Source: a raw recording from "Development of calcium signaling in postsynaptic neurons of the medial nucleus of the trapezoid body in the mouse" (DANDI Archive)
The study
MNTB neurons are glycinergic auditory brainstem relay cells, each driven by a giant glutamatergic synapse, the calyx of Held. The authors imaged calcium in brainstem slices from mice aged one day to three weeks, spanning hearing onset (about day 12), while giving transmitter receptor agonists or trains of electrical stimuli, to follow receptor-mediated calcium signalling with age.

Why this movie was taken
It is one of many stimulation recordings, not chosen for its content. Slice from a male mouse, postnatal day 21; widefield GCaMP fluorescence (brighter when calcium rises). Stimulation is listed as 100 Hz, but the file was named 50 Hz when acquired; stimulus times are not stored. Left: fluorescence, fixed contrast (1584 to 44,300 raw units), not bleach-corrected. Right: dF/F against each pixel's running 40 s median, linear trend removed; dark grey is no change, black -465.5%, white +1396.6%, so changes of a few percent would be practically invisible and slow changes are suppressed. Paired light and dark edges suggest movement; bands or uniform shifts may be optical. Every second raw frame from 31-223 of 240, about 2 s apart, 0 to 192.3 s; pixels binned 4x4, no motion correction. Spatial scale and orientation unknown.

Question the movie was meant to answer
Does fluorescence in the MNTB change during the recording with electrical stimulation at this age, and if so where, when and in what form?

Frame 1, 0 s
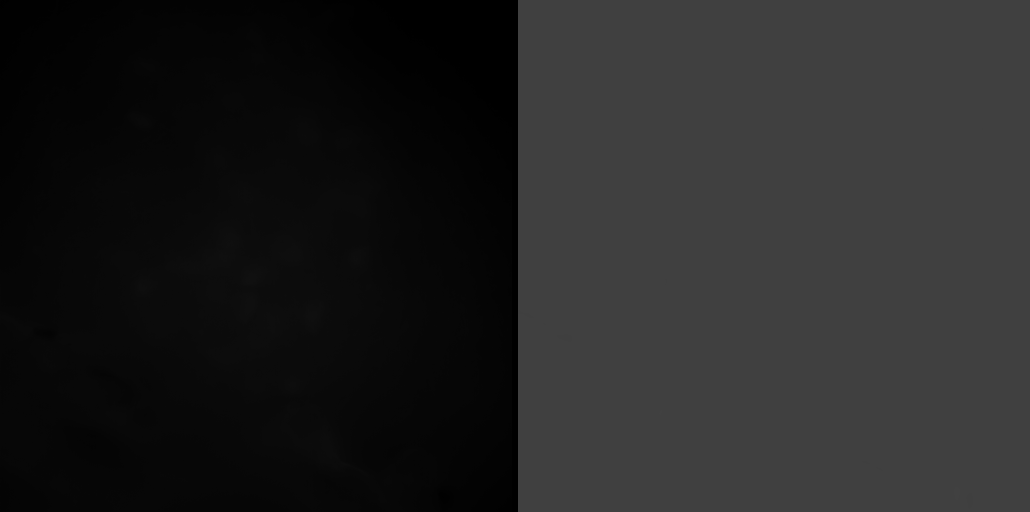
The MNTB's principal neurons are sign-inverting relays: each receives one giant calyx of Held from the opposite cochlear nucleus, and its glutamate drives precisely timed spikes that become glycinergic inhibition elsewhere in the auditory brainstem. In other work, postsynaptic calcium enters through voltage-gated channels during spikes and through NMDA and calcium-permeable AMPA receptors, with some store release through metabotropic receptors; pumps, exchangers and buffers then clear it. By P21, more than a week after hearing onset, NMDA currents have usually shrunk and spikes are brief, so each impulse probably admits little calcium. A train at 50 or 100 Hz (the records disagree) tests whether these small entries outpace clearance and sum into a somatic signal.

For now the tissue looks quiet. GCaMP is only faintly fluorescent, with a loose cluster of dim, rounded patches, probably cell bodies, in a diffuse haze likely from neuropil and out-of-focus cells. No cell stands out as strongly calcium-loaded, and dF/F is uniform, as expected at rest. That flatness cannot exclude small transients, because changes of a few percent are invisible on this scale. Dimness alone also cannot separate low calcium from weak indicator expression, and the patches cannot be confirmed as principal neurons rather than glia.

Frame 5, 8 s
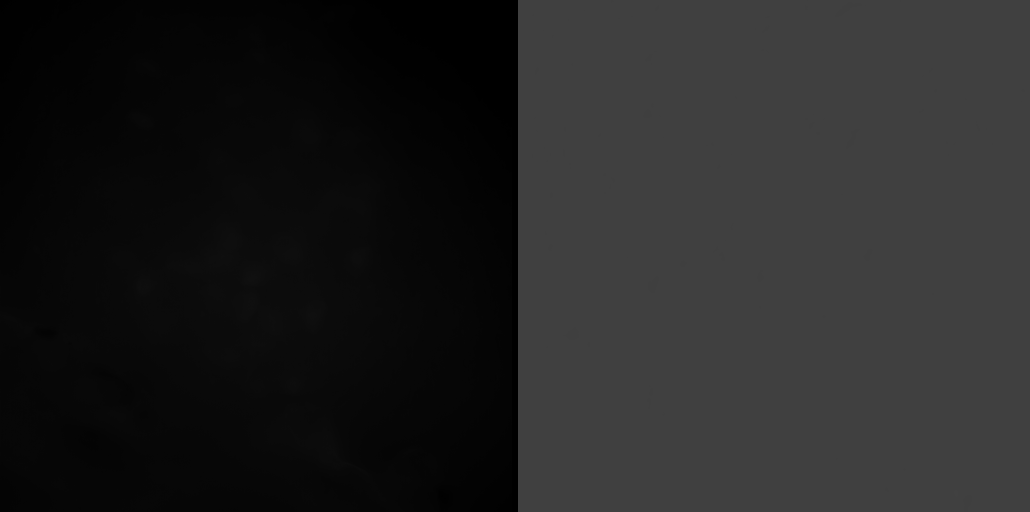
The cells give no sign of a driven calcium response in these 8 s. The same dim, rounded patches keep their places, and neither they nor the surrounding neuropil brightens together, as a synchronously driven group of calyces would be expected to make them do. The only shared change goes the other way: between 6 and 8 s the somata and neuropil together lose a little under 1% of their fluorescence. The barely visible dF/F specks at 8 s belong to this, because they are small falls, lying mostly at the edges of patches and of dark gaps in the tissue. A slight change in illumination, focus or position fits a loss shared by cells and haze better than calcium leaving every cell at once, and it rules out reading the specks as calcium release.

This cannot show that the synapses are silent. Either no train has been delivered yet, or a train produced too little somatic calcium to show against the haze. A brief transient could also decay partly between samples, although GCaMP usually stays bright for a second or more after a strong train.

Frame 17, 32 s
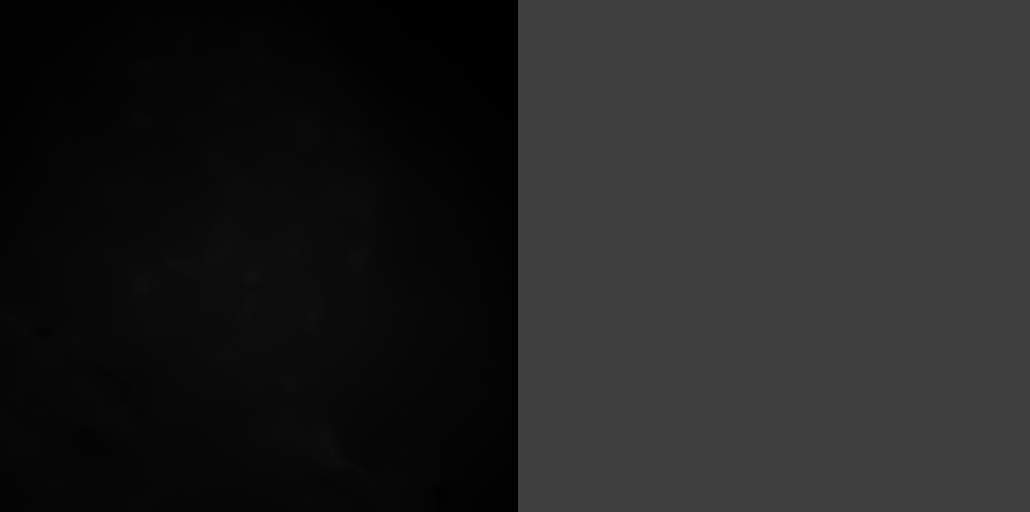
The MNTB cells show no shared calcium response from 8 to 32 s. The rounded patches stay dim in the same arrangement, and the somata and neuropil together keep within about half a percent of their level at 8 s, which a synchronous train response should have broken. One small elongated patch in the cluster does gain about a quarter in brightness above the local haze, gradually and alone. A gradual change in one cell could be slow calcium entry, but some patches also fluctuate as the tissue drifts slightly, so a focus change is at least as likely.

The dF/F specks of 8 s persist to about 12 s. The few at 32 s are again small falls, several at the same tissue edges as before, as expected of drifting structure rather than calcium release. The steady baseline argues against large, sustained calcium loading, as might follow damage or prolonged receptor activation. If a train fell in this window, the neurons probably kept pace with the entry, through brief spikes, small NMDA currents and fast buffering and extrusion, or the fibres were not recruited. Without stimulus times, an unstimulated baseline is equally plausible.

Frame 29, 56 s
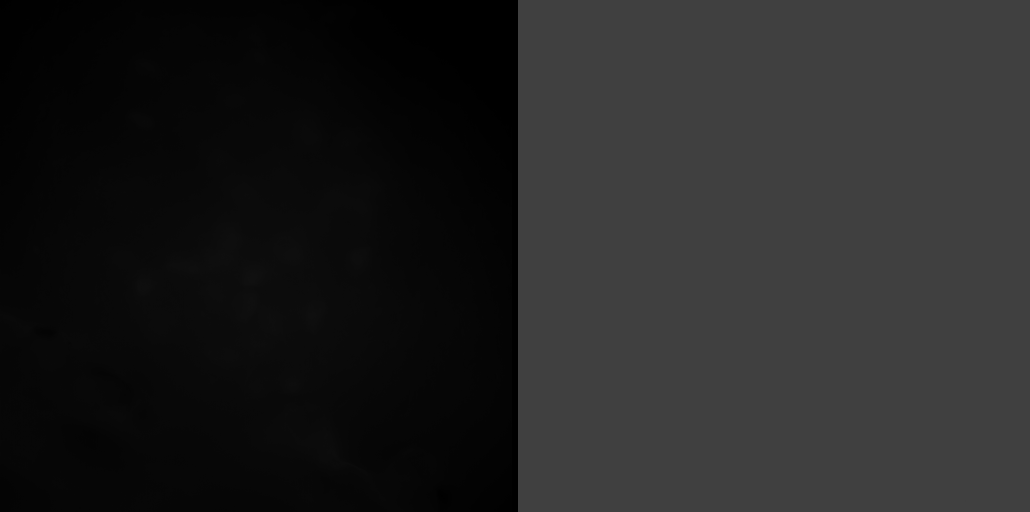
Most MNTB cells remain at their resting calcium level from 32 to 56 s. The rounded patches persist among the neuropil without brightening together. The elongated patch that was slowly brightening levels off by about 50 s, and by 56 s the brightest central soma stands about 7% further above its haze than at the start, too small and slow a change to assign to calcium yet.

At 36 s two opposite margins of the field brighten by almost 2% for one sample while the cells between them do not change. Synaptic calcium should favour somata and fibre tracts over two empty margins, so a brief illumination or camera-timing change is likelier. The faint dF/F specks of 32 s fade by about 40 s.

Nearly a minute without a large event also gives no sign of spontaneous calcium waves, in neurons or glia, at the times sampled. In other work, bursting activity generated in the cochlea drives this pathway before hearing onset, but a slice lacks that input and P21 is past that stage, so quiet between trains is expected. Whether the afferent fibres have been stimulated yet remains unknown.

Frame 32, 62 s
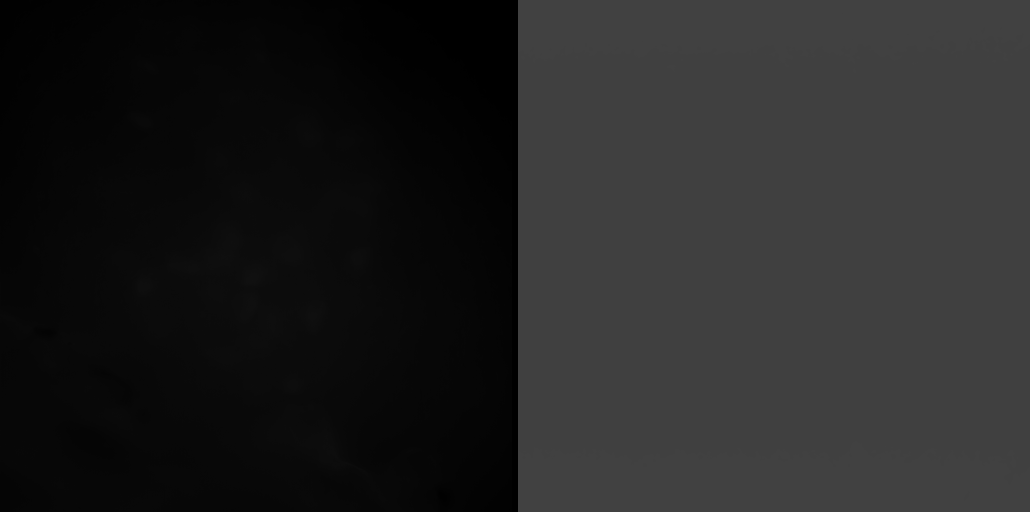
The cells again show no synchronous calcium response between 56 and 62 s. The rounded patches stay dim and in the same arrangement, and the brightest central soma creeps up by only a few percent of its signal above the haze. The one abrupt change, at 62 s, is a brightening of about 3% at two opposite margins of the field, with ragged, nearly straight inner borders; the cell cluster between them gains only about half a percent. A weaker brightening of the same margins lasted one sample at 36 s.

Those borders ignore the cell cluster. Calcium entering through synaptically driven spikes should follow somata, dendrites or fibre tracts, and a glial wave should have a curved, advancing front. A brief change in illumination or in camera timing is therefore the likelier cause, and similar margin flicker occurs in other recordings of this study. The shift could coincide with a stimulus artefact, but without stimulus times that is only a guess. It is not evidence that calyces were recruited, and a small cellular response could be hidden within it.

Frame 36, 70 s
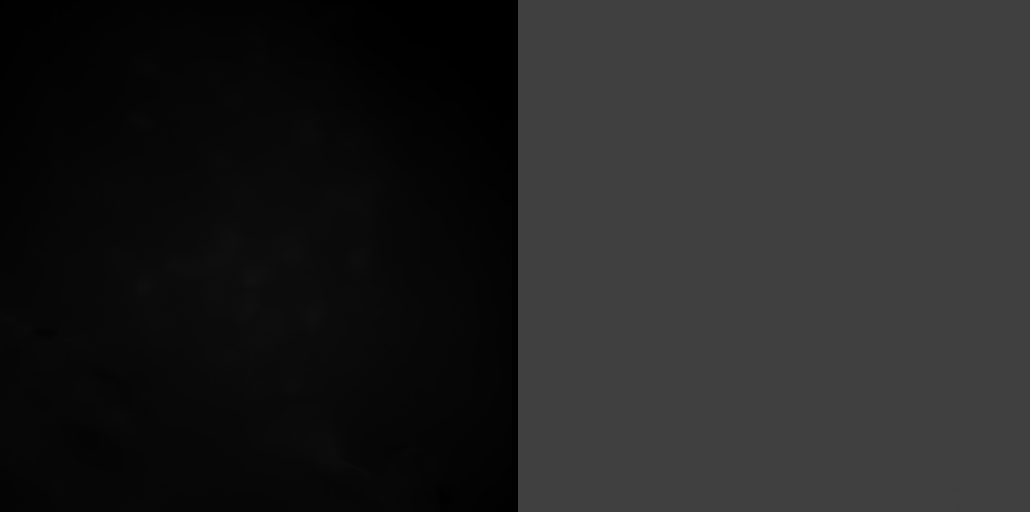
The MNTB cells give no delayed shared response from 62 to 70 s. The brightening of the two margins has gone by 64 s, and most rounded patches keep their brightness at 64, 66 and 70 s. One patch at the edge of the cluster becomes harder to see, which fits slight defocus better than a fall in calcium. The few dF/F specks at 66 and 70 s are small falls at the edges of dark tissue gaps, including one gap marked at both times, so they report slight tissue movement.

The brightest central soma is the exception. By 70 s it stands about 13% further above the haze than in the first 20 s, in a gradual climb that showed no jump at 62 s. Slow calcium loading of one cell is possible, but so is a slow change in focus.

The lack of any group response weakens the idea that the margin shift marked an effective train. Strong somatic loading should have left GCaMP bright in several neurons about 2 s later, because calcium extrusion and indicator unbinding take time. A weak response that cleared between samples remains possible, as does the absence of any stimulus here.

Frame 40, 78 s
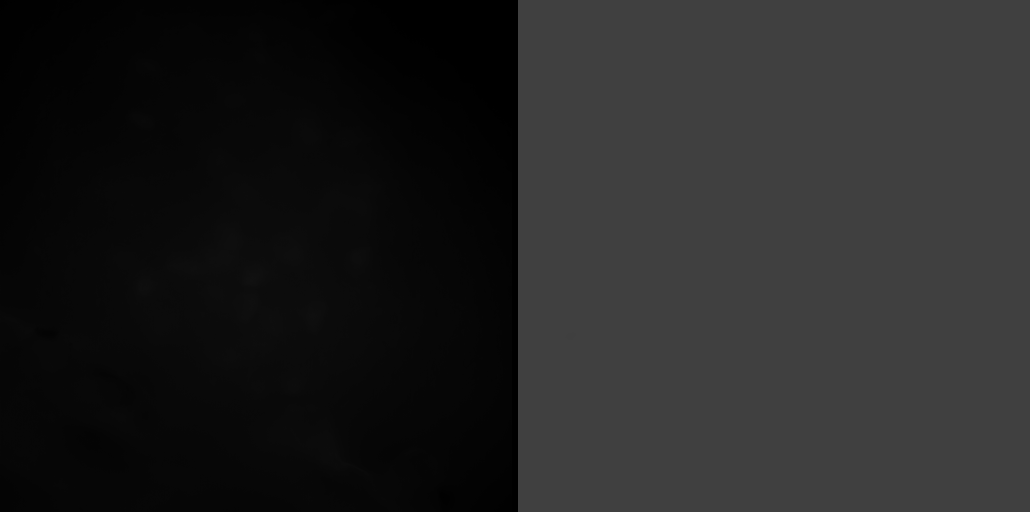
One MNTB cell is slowly brightening while its neighbours rest. By 78 s the brightest central soma, probably a principal neuron, stands nearly a fifth further above the surrounding haze than at the start. The other rounded patches and the neuropil are no brighter than at 70 s and keep their places, so this is not the group response expected when many calyces are driven together. A climb spread over tens of seconds is also far slower than spike-driven entry, which should rise during a train and fall within seconds. Gradual calcium loading of a single cell is possible, through a leaky membrane or slow store release, but a small change in focus is not excluded.

By 78 s, 16 s have passed since the margins brightened, and the cells show no shared late rise. In other work, metabotropic glutamate receptors can release stored calcium over seconds after strong trains, so this gives no support for a large response of that kind across the nucleus. The stable arrangement also gives no sign of gross swelling or tissue displacement. Whether any train has yet been delivered remains unknown.

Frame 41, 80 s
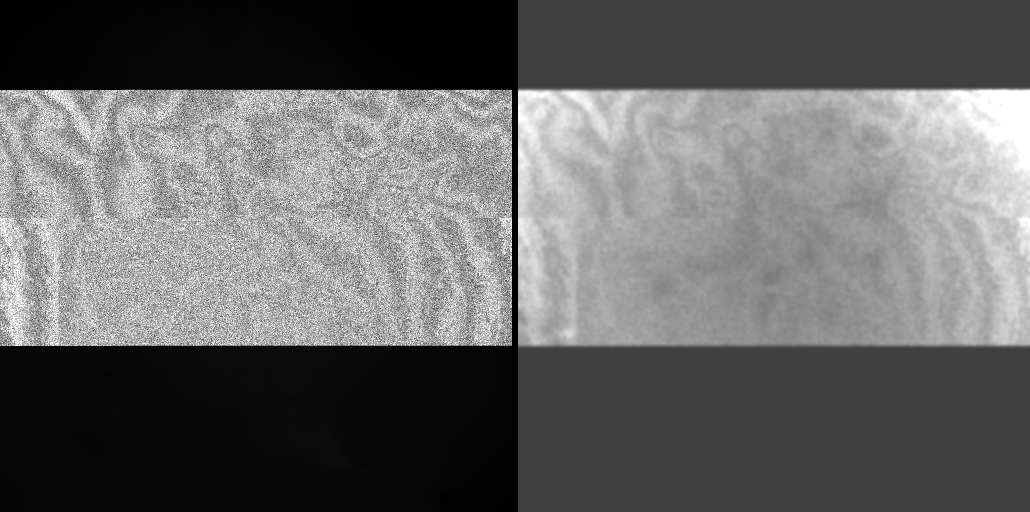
The MNTB cells' calcium cannot be read at 80 s, because a huge burst of signal replaces the image in the band containing the cluster. Calcium is an implausible source: the band has ruler-straight borders across the whole field, a seam along its middle and swirling fringes that ignore the somata, while tissue outside it stays dim. Extra light is implausible too. The signal is about ten to fifteen times rest, which should raise the photon noise three- to fourfold, yet neighbouring points scatter about two hundred times more than at rest. The image data for that band were probably corrupted during readout or storage.

Within the band, the somata are no brighter than the haze around them, so the burst carries no usable record of the cells. dF/F appears to rise least over the brighter patches, and most toward the dim edge of the field, only because a roughly even false signal is divided by a higher or lower resting fluorescence. It says nothing about glutamate responses. A real response could be hidden beneath, and whether this coincided with a train is unknown; lingering brightness in several somata afterwards would be the useful test.

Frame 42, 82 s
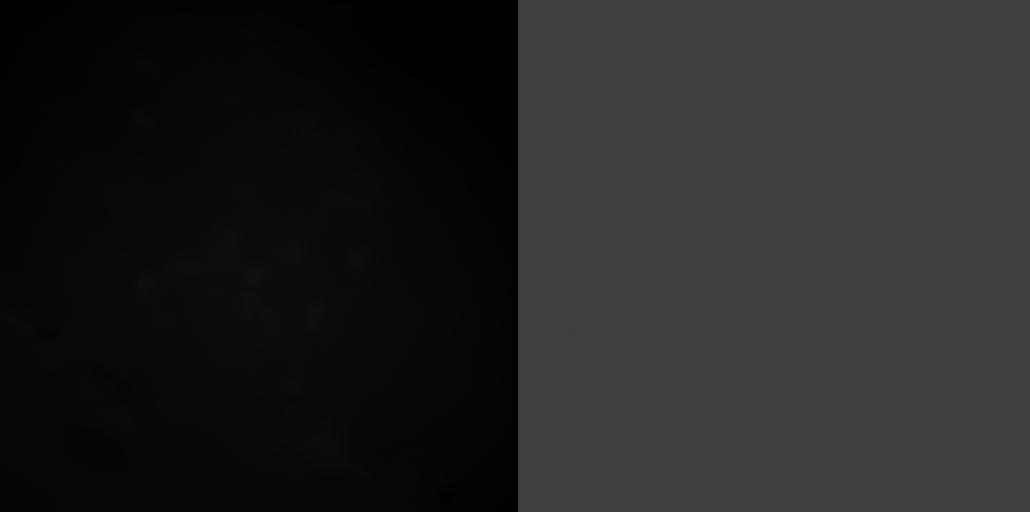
The MNTB cells reappear at 82 s much as they were at 78 s, with no lingering group signal after the burst. The rounded patches are dim and in the same arrangement, and dF/F is uniform again both inside and outside the former band. The test set at 80 s therefore gives no support for a strong train response: heavy entry through spikes and glutamate receptors should probably have left several GCaMP-filled somata bright about 2 s later. A signal of several hundred percent vanishing everywhere at once also fits corrupted image data far better than cellular clearance.

The central soma that was already brightening stands about a fifth further above its haze than at the start, barely different from 78 s. Its slow climb runs through the burst without a step, so nothing suggests that the burst marked the event that drives it. The unchanged patches also give no sign of gross bleaching, swelling or displacement of the cells. A train could still have coincided with the burst, because a brief, modest response might have been cleared already.

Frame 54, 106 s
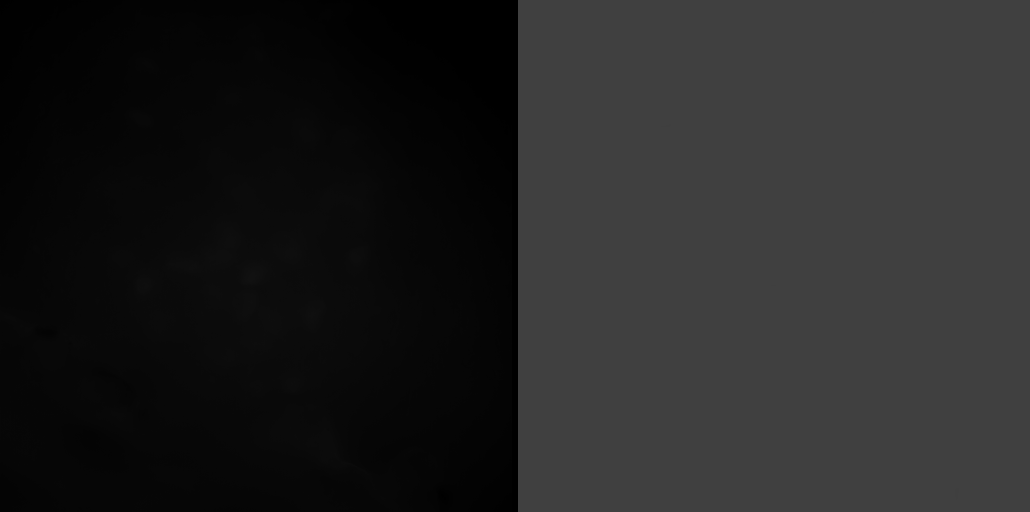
One central MNTB soma brightens markedly from 82 to 106 s while the rest of the nucleus stays quiet. Its signal above the surrounding haze grows from about a fifth to more than 40% over its level at the start, only about 3% of the total fluorescence there because haze dominates. The soma keeps its outline and place, and neighbouring somata hold steady, so a real rise in GCaMP fluorescence in this cell, probably from calcium, is likelier than movement; a local focus change is not excluded. The slow dF/F baseline absorbs it, which is why dF/F looks uniform.

This is not the form of a driven train. A steady climb over 25 s in one cell fits gradual loading, perhaps failing clearance or a leaky membrane in a cell stressed by slicing, better than spikes locked to a common stimulus. The climb began before the burst. In other work, astrocytes answer 1-2 s trains at 50 Hz in many cells at once (thalamus, PMC3314995); no such spread appears here. For the other cells, ineffective stimulation, no stimulation yet, and weak or well-cleared calcium entry all remain possible.

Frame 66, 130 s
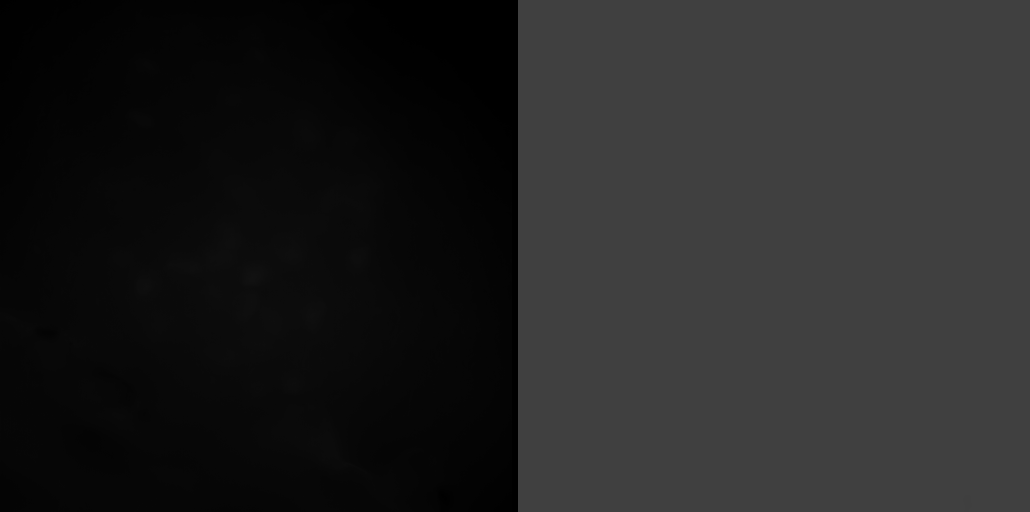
The bright central MNTB soma stops climbing and holds its raised level from 106 to 130 s. It stands about 45% further above the local haze than in the first 20 s, while the other rounded patches stay dim and level. A plateau means that, if calcium is the cause, entry and clearance in this cell have come into a new balance; a pure spike-train response would already be decaying. It remains one cell, with no spread to neighbours or neuropil.

At 116 s two opposite margins of the field brighten by about 3% for one sample, with nearly straight inner borders and no change in the somata, which again fits illumination or camera timing rather than glutamate. The remaining cells, 50 s past the burst by the end, show no sign of delayed overload or gross swelling. Quiet between inputs fits mature MNTB neurons: in other work, low-threshold potassium channels limit firing to about one spike per calyx input, so little calcium should enter without afferent drive. That is only a possible explanation, because the movie does not record voltage. Unrecruited fibres or no train in this window remain equally possible.

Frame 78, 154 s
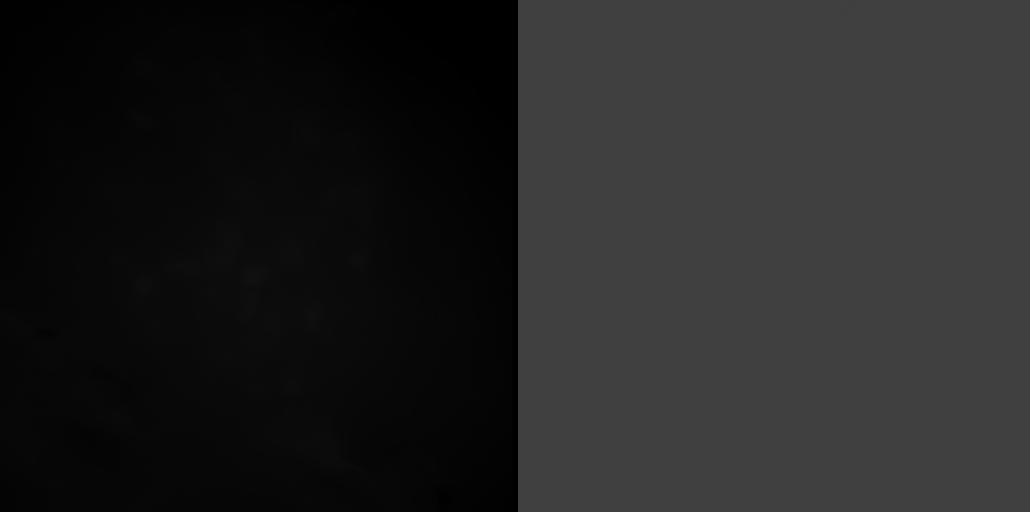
The raised central MNTB soma holds its level until about 140 s and then begins a slow decline, still about 40% further above its haze than at the start by 154 s. The other rounded patches stay dim and in place. A fall that takes tens of seconds is far slower than GCaMP unbinding or normal somatic extrusion after spikes, so if it reports calcium, this cell is clearing a sustained load, not the tail of a train.

From about 134 s the two opposite margins of the field become about 3% brighter, and they flicker back at 146 and 152 s while the cluster between them barely changes. The dF/F falls there at those times are therefore returns toward the earlier level, not calcium leaving cells. Dark gaps beside the cluster, possibly vessels or fibre bundles lacking indicator, keep their outlines, so the tissue shows no gross swelling.

If a train fell here, calcium-binding proteins, which mature MNTB neurons are reported to contain, could blunt each small entry before GCaMP reports it. That cannot be separated from unrecruited fibres, weak indicator expression or no train.

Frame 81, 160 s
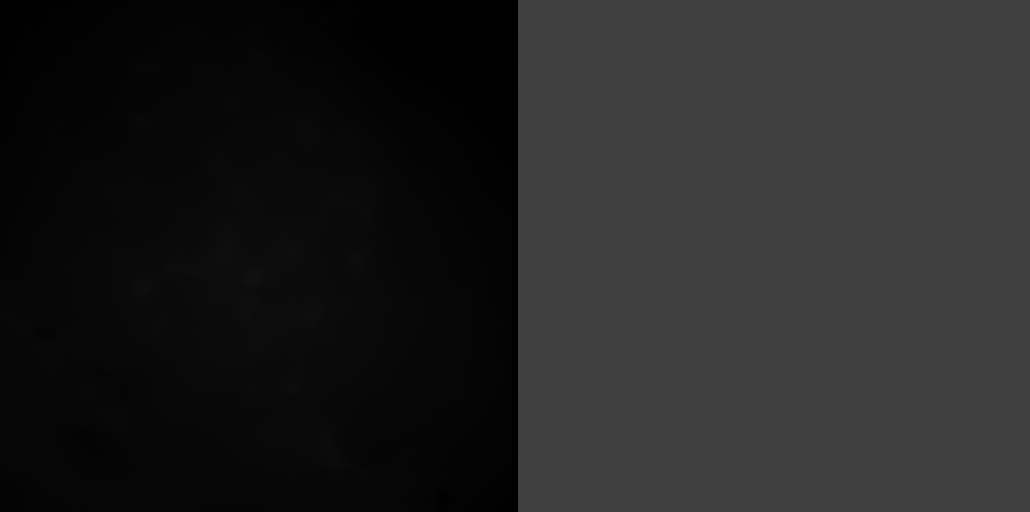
The MNTB cells show no calcium response that can be assigned to a stimulus from 154 to 160 s. The central soma that rose earlier stays raised but edges downward, and the other patches and neuropil between the margins do not brighten.

The visible dF/F changes belong to the margins. They darken at 156 s, recover at 158 s and darken again at 160 s, continuing the alternation of the last 20 s. At 62 s the change was a brightening in narrower strips; here the margins drop back from a raised state to roughly their level before 134 s, and the running baseline makes that look like a loss. Straight inner borders and switching within 2 s fit illumination or camera timing, not calcium, and the same kind of flicker appears in other recordings of this study. One contour at 160 s curves near a tissue strip away from the cluster, but a spreading glial wave should have persisted and advanced through 158 s. Repeated stimulus artefacts remain a guess, and a small cellular response near the margins could be hidden within such shifts.

